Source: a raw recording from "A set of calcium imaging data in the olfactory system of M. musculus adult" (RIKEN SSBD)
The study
Two-photon GCaMP imaging in living adult mice of sensory neurons, their axon terminals in olfactory bulb glomeruli, and mitral/tufted cells, comparing activity during nasal airflow (natural breathing, artificial sniffing or continuous flow) and during odors at several dilutions.

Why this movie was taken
It is one trial of a series pairing guaiacol or acetophenone with periodic or continuous airflow. Here: guaiacol 1:1000, continuous airflow in place of sniff pulses (inferred; the odor itself may be pulsed). The signal is from mitral/tufted cells, probably their dendrites in glomeruli (inferred); GCaMP variant not recorded. Both panels show the same 509 x 24 µm strip, 0.66 µm per displayed pixel (enlarged 3x). Top: gray fluorescence. Bottom: dF/F against the mean of 47-52 s, blurred by 4 µm: black no change, red +30%, yellow +80%, white +150% or more, blue -25%, cyan -50%. 207 frames, 0.106 s apart, each the mean of 3 scans, cover 47.0-68.8 s of a 76 s recording. Odor onset is not recorded; about 54 s is inferred from signals in sampled trials. No motion or bleaching correction; detector offset not subtracted. The trial was not chosen for its content and may be uneventful.

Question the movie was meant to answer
Does mitral/tufted fluorescence change around odor presentation under continuous airflow, and if so where, when and in which direction?

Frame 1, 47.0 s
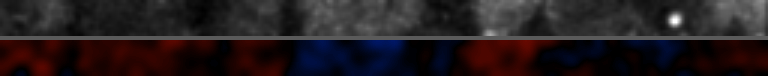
Mitral and tufted cells are the output neurons of the olfactory bulb. Each sends an apical dendrite into one glomerulus, where it receives glutamate from sensory axons that all express the same odorant receptor, so sister cells of a glomerulus share their input. Periglomerular, short-axon and granule cells inhibit them, which means an odor can raise or lower their firing. GCaMP reports the calcium that enters with spikes and synaptic drive, smoothed over a fraction of a second or more. In other studies, sensory neurons also respond to the mechanical pull of airflow, and sniffing packages input into rhythmic bursts. Continuous flow removes that rhythm, so this trial asks what guaiacol does without it.

Before the inferred odor onset, the cells appear to be in a resting but not silent state. Labelled neuropil forms patches tens of micrometers wide with dim gaps between them, probably dendritic tufts of separate glomeruli; the one compact bright spot may be a soma or a thick dendrite. Calcium departs only weakly from the baseline mean: several patches sit slightly above it, while a central one sits slightly below. This patch-by-patch difference suggests spontaneous or flow-driven activity that varies between glomeruli, although one frame cannot exclude slight tissue movement.

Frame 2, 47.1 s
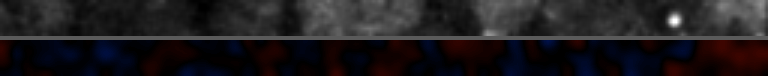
The mitral/tufted population still looks at rest, and the differences between patches seen 0.1 s ago did not last. The central patch that sat about 4% below baseline is now at it, and the patch beside the bright edge structure has lost its elevation of about 8%. Only the strip's end stays some 5% up.

The labelled tissue shifts sideways by well under 0.1 µm, and the compact bright spot stays within about 2% of its mean, so movement of the whole field explains these changes poorly. Photon noise averaged over a whole tuft patch is only about 1%, so a change of 5-9% in one patch but not in all probably reflects local calcium, with brief spontaneous or flow-driven input starting and stopping; movement in depth confined to one patch is not excluded. In other work, resting glomeruli differ in basal activity, part of it driven by airflow [PMC13116878]. GCaMP can shed so small an increment within a frame or two. Such changes show the level of ongoing activity, and an odor response should be larger, outlast them and stay tied to particular tufts.

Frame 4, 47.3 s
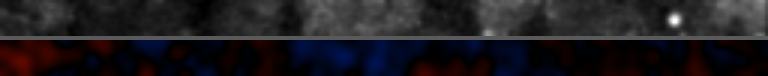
The mitral/tufted population still shows no sustained response; the weak departures from baseline keep reshuffling. The labelled neuropil at one end of the strip rises about 5% above its baseline, but only in the latest frame. A small burst of spikes or glutamate input could do this, since GCaMP can rise within about 0.1 s, but this neuropil is dim, so photon noise weighs more heavily there. Calcium entry should leave an elevation that fades over the next few frames.

The broad central patch, probably one or more glomerular tufts, dips about 4% below baseline again after sitting at it, much as it did at 47.0 s. It falls as a unit while the neighbouring patches and the bright spot hold still, so movement of the brain through the focal plane is an unlikely cause. A lull in spontaneous or flow-driven input to this glomerulus fits better, although two occurrences do not establish a rhythm. Inhibition by local interneurons remains possible, but so brief a dip does not demonstrate it.

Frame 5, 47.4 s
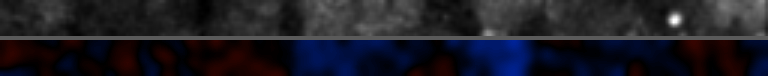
Calcium in two neighbouring tuft patches now appears to sit below its baseline mean, the first weak departure that holds together beyond one frame. The broad central patch stays about 5% low for a second frame, with a sharp border matching the edge of its labelled neuropil. The patch beside the bright edge structure, only about 2% low 0.1 s ago, falls to about 10% below.

That bright structure and the dark gap beside it barely shift sideways, and the bright spot and other patches stay near baseline, so movement explains this drop poorly. These tufts are more likely in a trough between spontaneous or flow-driven bursts, as calcium is cleared and GCaMP unbinds. Because the baseline averages 47-52 s, a dip need not mean active inhibition, though interneurons could contribute.

The rise in the dim neuropil at the far end has mostly faded within one frame; at about 5% it was small enough to be a brief input or noise. All this precedes the inferred odor onset.

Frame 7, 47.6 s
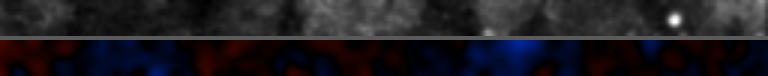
The two tuft patches that dipped together now part ways, so they probably do not share one activity trough or one movement. Calcium signal in the broad central patch returns to slightly above baseline within 0.1 s and stays there. The change, about 7%, is several times the photon noise expected for so large a patch and takes in the whole tuft at once, so a small burst of input lifting GCaMP back to its average is the likeliest cause.

The patch beside the bright edge structure stays low throughout, about 11% below baseline and then 6%. A deficit lasting at least 0.2 s, while its neighbour recovers and the outlines barely shift, is better evidence for local calcium lying below its average. Its mitral/tufted dendrites may simply be between spontaneous or flow-driven bursts; local inhibition is possible but not shown.

A fainter dip in dim neuropil toward the opposite end lasts two frames, too little to separate from noise. All this still precedes the inferred odor onset.

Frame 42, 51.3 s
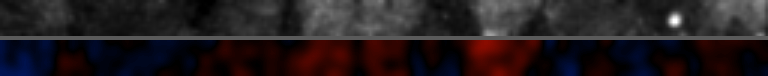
The mitral/tufted population still shows no lasting change before the inferred odor onset, but two glomerular patches keep fluctuating on their own. The patch beside the bright edge structure loses its deficit by about 48.1 s, rises to about 12% above baseline near 49.5 s, and sits just above it from 50.6 s. The broad central patch swings between about 10% above and 9% below baseline, each swing lasting 0.1-0.3 s. The two do not rise and fall together, as expected if each receives its own spontaneous or flow-driven input.

In the latest frame the edge patch rises by about 10% and the central patch by about 6%, a coincidence rather than the rule so far. The bright structure at the strip edge brightens with its patch, while the compact bright spot and the other neuropil stay put, so these are probably brief bursts in both sets of dendrites rather than movement.

Dim neuropil at the far end has been a few percent low for about 0.3 s, after being slightly above baseline at 50.7 s. This is near the noise there, so it says little about local calcium.

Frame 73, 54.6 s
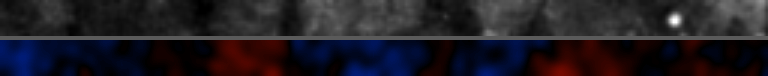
The mitral/tufted cells show no clear odor response in the first half second after the inferred onset, although guaiacol may not yet have reached the epithelium and driven the bulb. Until then the spontaneous or flow-driven swings continue: the broad central patch reaches about 13% above baseline at 52.5 s and about 8% at 53.9-54.0 s, the edge patch about 13% at 53.3 s. The edge patch rises weakly again at 54.4-54.5 s, and both patches are about 5% below baseline at 54.6 s. Falls of 5-10% per frame have occurred throughout the resting period without shift of the tissue, so neither movement nor odor-driven inhibition is needed to explain them.

The best candidates for real odor activity lie in neuropil that was quiet before. The dimmer patch flanking the broad central one rises over three frames to about 7% above baseline, its highest so far, and keeps rising while its neighbour falls. Neuropil beyond the edge patch jumps to about 6%, only in the latest frame but also outside its resting range. Weak excitation of these tufts could do this, but it must persist to count.

The dim far end flickers within its resting range.

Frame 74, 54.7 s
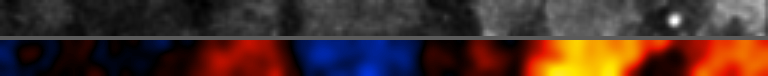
Guaiacol now probably excites mitral/tufted cells of at least three glomeruli, about 0.7 s after the inferred onset. Tuft neuropil beyond the edge patch, faintly raised at 54.6 s, climbs to roughly 70% above baseline within one frame. That earlier rise was therefore probably the start of a response. Neuropil at the strip's end, beyond the compact bright spot, follows from near baseline to about 40% above. The spot and the dim tissue around it change by less than a tenth, so a general brightening does not explain this, and the rise far exceeds earlier flicker. Odor-driven glutamate release from sensory axons, followed by dendritic spikes, could load calcium this fast.

The patch flanking the broad central one more than doubles its rise, to about 18%, so its weak climb over the previous frames was probably the onset of a smaller response. The central patch moves the other way, to about 11% below baseline, already at or beyond the lowest of its resting swings. Lateral inhibition by interneurons driven from the excited glomeruli could cause this, as could loss of its own flow-driven input. The edge patch has turned from about 5% below baseline to 8% above.

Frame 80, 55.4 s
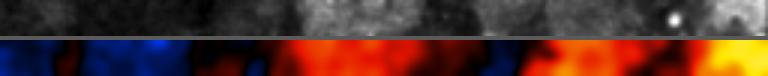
Guaiacol now drives mitral/tufted tufts in a staggered pattern rather than one common rise. Neuropil beyond the edge patch peaks at about 80% near 54.8 s and falls to about 15% above baseline by 55.1-55.2 s. The strip's end peaks later, above 100% at 55.0 s, and decays more slowly. Both rise again in the latest frame, about 0.6 s after their first rise. Pulsed odor, residual breathing or recurrent bulb activity could cause this repeat, but two rises do not establish a rhythm.

The edge patch reverses sign: it rises to about 23% above baseline at 54.8 s, nearly twice its largest resting swing and with its own peak separated from its neighbour's, then slips just below baseline by 55.3 s. Its tufts are therefore excited briefly before that drive is lost or overridden by inhibition. The flanking patch's rise is equally brief, gone by 55.1 s.

The broad central patch deepens its dip to about 18% at 54.8-54.9 s, then climbs to roughly 45% above baseline at 55.3 s. Early lateral inhibition followed by release, or delayed sensory input, would fit. Its fixed borders and the stationary bright spot argue against movement. Dim neuropil toward the opposite end drops abruptly at 54.9-55.0 s and stays low, perhaps inhibited.

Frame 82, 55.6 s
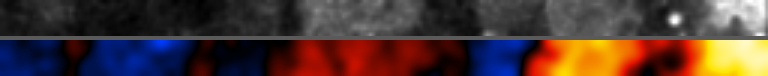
Guaiacol's second wave of excitation is now building in the same mitral/tufted tufts as the first, while the broad central patch moves the opposite way. Calcium signal in neuropil beyond the edge patch climbs from about 40% to 60% above baseline by 55.5 s, and the strip's end passes 100% again; both then hold at 55.6 s. Return to these same two sites strengthens the case for repeated synaptic drive, with glutamate input and spikes reloading calcium before it has cleared.

The central patch falls to about 20% above baseline in one frame, then levels off. It also dipped during the first wave and rose between waves, so its tufts may receive inhibition from interneurons driven by these glomeruli, or simply have later sensory input.

The edge patch, excited in the first wave, does not join the second. It sinks to about 12% below baseline beside its excited neighbour, with a sharp border between them and the bright spot stationary. Local inhibition is plausible, though it dipped this far before odor. Dim neuropil toward the opposite end remains low.

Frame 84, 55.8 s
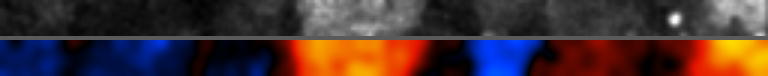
Guaiacol's second wave is ending in one tuft group as the broad central patch starts its own second rise, so these mitral/tufted cells again alternate. Calcium signal in neuropil beyond the edge patch falls from about 60% to roughly 12% above baseline in 0.2 s, as input and spiking wane and calcium is cleared. The strip's end drops to about 60%, still well above, again suggesting a larger load or longer input.

The central patch climbs from about 17% to 50% within its usual borders. Its repeated lag fits later sensory drive or rebound from inhibition. It rises while the strip's end is still raised but falling; because GCaMP signal outlasts spiking, this does not rule out inhibition from there that has already been released.

The edge patch sinks further, to about 23% below baseline, twice its deepest resting dip, even as its excited neighbour fades. Inhibition by that neighbour would therefore have to outlast its activity; inhibition driven from the central patch, or withdrawn excitation, also fits. Dim neuropil toward the opposite end stays low.

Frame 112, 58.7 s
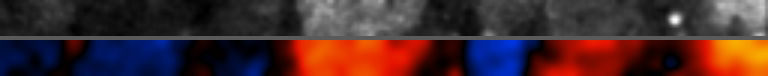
About 4 s after the first rise, guaiacol still drives the same mitral/tufted tufts in alternation, now through a seventh wave, so the repeats are a sustained rhythm. Neuropil beyond the edge patch climbs from about 10% above baseline at 58.2 s to 65% at 58.5 s, and is back near 45% by 58.6 s. The strip's end moves with it, peaking near 90%; its peaks have declined gently from above 100%, while its neighbour's have not. The broad central patch runs opposite, sinking from about 47% to 17% before recovering to about 36%. It no longer reaches baseline, either because calcium has not cleared between waves or because its drive has gained a steady part.

The waves recur every 0.61 s, as regularly as a machine. No such period was present under the same airflow before odor, whereas a companion trial with pulsed air already shows it at rest in these patches. Odor delivered in pulses therefore explains the rhythm better than residual breathing, with glomeruli differing in phase through input delay or inhibition.

The edge patch stays about 10-20% below baseline, lowest when the central patch is high. It looks suppressed far longer than in its brief pre-odor dips, through interneuron inhibition or lost excitatory drive. Dim neuropil toward the opposite end also stays low, while the bright spot holds its place, arguing against movement.

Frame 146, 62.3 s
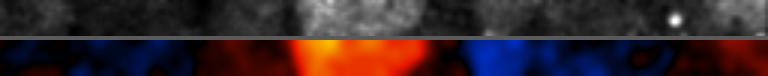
Guaiacol's response has changed from an alternating rhythm to a mostly steady state, with one glomerular tuft group still strongly active. The rhythm ends abruptly after a tenth wave at 60.3 s, which is as large as the earlier ones beyond the edge patch (about 65%). By 61.7-62.3 s, about one former cycle, the strip's end is only some 10% above baseline and its neighbour just below it. An undiminished last wave points to the end of odor pulses rather than receptor adaptation.

The broad central patch stops dipping at that moment and holds near 45-55% above baseline, the height of its former peaks. Indicator decay alone would not hold it there, so continued sensory input, persistent firing or release from inhibition probably maintains it. Its dim flanking neuropil, near baseline through most of the rhythm, rises to about 10% as the waves stop. In other work, mitral/tufted glomeruli suppressed during odor often become active after it [PMC13066794], so both changes may be partly rebound.

The edge patch reaches its lowest, about 27% below baseline, at 61.2 s and is then some 11-19% low although its neighbour is quiet, so that neighbour's activity cannot readily explain it. Inhibition linked to the central patch, or lost excitation, fits better. Dim neuropil at the opposite end has recovered almost to baseline.

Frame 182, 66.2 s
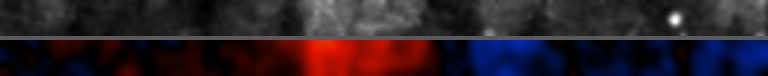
Guaiacol's lasting excitation is fading. Calcium in the broad central patch has declined from about 45% to about 20% above baseline, passing 37% near 63.5 s and 30% at 65.5 s, with a short step down to about 20% at 65.7 s. Decay over seconds is slower than GCaMP clearance alone would predict, so these mitral/tufted tufts are probably losing residual sensory input or persistent firing. The flanking neuropil remains weakly raised, and the dim opposite end is back near baseline.

The strip's end, once the most strongly driven site, crosses baseline near 64 s and now lies about 8% below it, still sinking. After-inhibition or adapted sensory drive could explain this. A second guaiacol trial shows the same slow decline here and an acetophenone trial of the same strip does not, so bleaching or depth drift is a weaker explanation, though not excluded.

The edge patch, some 10-20% low for most of this time, comes within a few percent of baseline from 65.5 to 65.8 s, then falls again to about 10% below. Its suppression is therefore reversible. Being near baseline while the central patch was still 20-30% up weakens my suggestion that central activity inhibits it.

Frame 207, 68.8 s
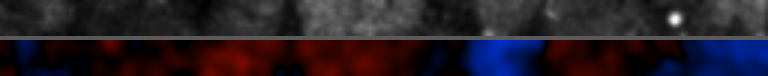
Guaiacol's excitation has nearly ended, but the mitral/tufted network has not fully returned to its pre-odor state. Calcium in the broad central patch has dropped from about 20% to within 10% of baseline by 68 s and stays there, so the input or persistent firing that sustained it has probably stopped. The flanking patch stays about 10% raised, now above its neighbour; its signal is therefore not simply out-of-focus light from the central tufts, and may come from a separate glomerulus.

The edge patch is no longer steadily suppressed. It returns to baseline at 66.5-66.9 s, falls to about 17% below, touches baseline again near 68.0 s, and ends about 14% low. Spontaneous or flow-driven swings like those before odor have apparently resumed around a somewhat lower mean. These swings continue after central activity has gone, which further weakens central-driven inhibition as the cause; reduced excitatory drive or slow inhibition remain possible. The strip's end, by contrast, stays steadily about 11% low. Neuropil beyond the edge patch is near baseline, and the dim opposite end only flickers.

Under continuous airflow, then, this trial shows glomerulus-specific changes of both signs: rhythmic early excitation, then sustained central excitation, and decreases that outlast the response and that the movie cannot fully explain.

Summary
Mitral and tufted cells receive odor-specific input from sensory axons in glomeruli, where local interneurons shape their output. GCaMP follows the calcium entering with synaptic drive and spikes. From 47 to about 54.5 s, tufts showed only short swings of up to 13%, mainly in the central and edge patches, independent of each other and probably real activity rather than movement. At 54.6-54.7 s, neuropil beyond the edge patch and at the strip's end rose steeply; the edge and flanking patches rose briefly by about 20%, while the central patch dipped by about 18%. The central patch then rose strongly from about 55.1 s. Until about 60.4 s, ten waves recurred every 0.61 s, the central patch opposite in phase to the other two sites. The rhythm then stopped abruptly: those sites were nearly quiet by 61.7 s, but the central tufts held about 50% above baseline, declined steadily and were near baseline by 68 s. The edge patch averaged about 15% low during the rhythm, reached 27% low at 61.2 s, and touched baseline again from 65.5 s. Guaiacol therefore probably recruited, phased and suppressed different glomerular channels.

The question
Partly answered. Fluorescence clearly changes in both directions, beginning at 54.6-54.7 s. Increases occur beyond the edge patch and at the strip's end (54.7-55.0 s), briefly in the edge and flanking patches (54.7-55.0 s), then centrally (55.1 s onward). Decreases occur briefly in the central patch (54.6-55.0 s), in dim neuropil at the opposite end (55.0-60.6 s), and for longer in the edge patch (58.7, 61.2 s). The 47.0 and 47.6 s frames show how small the earlier fluctuations were. Fixed patch borders and the stationary bright spot make movement a poor explanation for the large rises. A second guaiacol trial under continuous flow repeats the sequence closely. A pulsed-air trial shows swings every 0.6 s before odor in the central, flanking and edge patches and at the strip's end, which are absent here, so continuous flow removes the air-driven rhythm. Attribution to guaiacol remains inferred because odor timing is unrecorded and no odor-free trial was examined. Percentages are approximate, and too small in dim tissue, because detector offset remains.

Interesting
1. A 0.61 s rhythm appears with the response despite continuous airflow, and not before it. The same period and ten waves appear in the second guaiacol trial and in a continuous-flow acetophenone trial, though in different patches, so an external source, most simply pulsed odor, is more likely than breathing or bulb circuitry. I am confident of the rhythm, fairly sure of an external source. Record valve and respiration signals, and image sensory terminals.

2. The central patch dips first, then peaks between its neighbours' peaks, and loses its troughs when their waves end, holding at its former peak height. Periodic inhibition fits this well; delayed sensory input could explain the phase but less easily the plateau. I am sure of the phase relation and unsure of the mechanism. Image sensory terminals in the same glomeruli, and block GABA receptors locally.

3. Activity outlasts the rhythm: central excitation lasts several seconds, the flanking patch becomes raised, and the strip's end sinks about 11% below baseline. In other work, mitral/tufted glomeruli often invert their response after odor ends [PMC13066794]. Lingering odor, persistent firing or slow inhibition are possible; the central plateau is clear, and the decrease at the strip's end recurs with guaiacol but not with acetophenone, which weakens drift as the cause. Measure odor with a photoionization detector, add a calcium-insensitive marker, and vary odor duration.

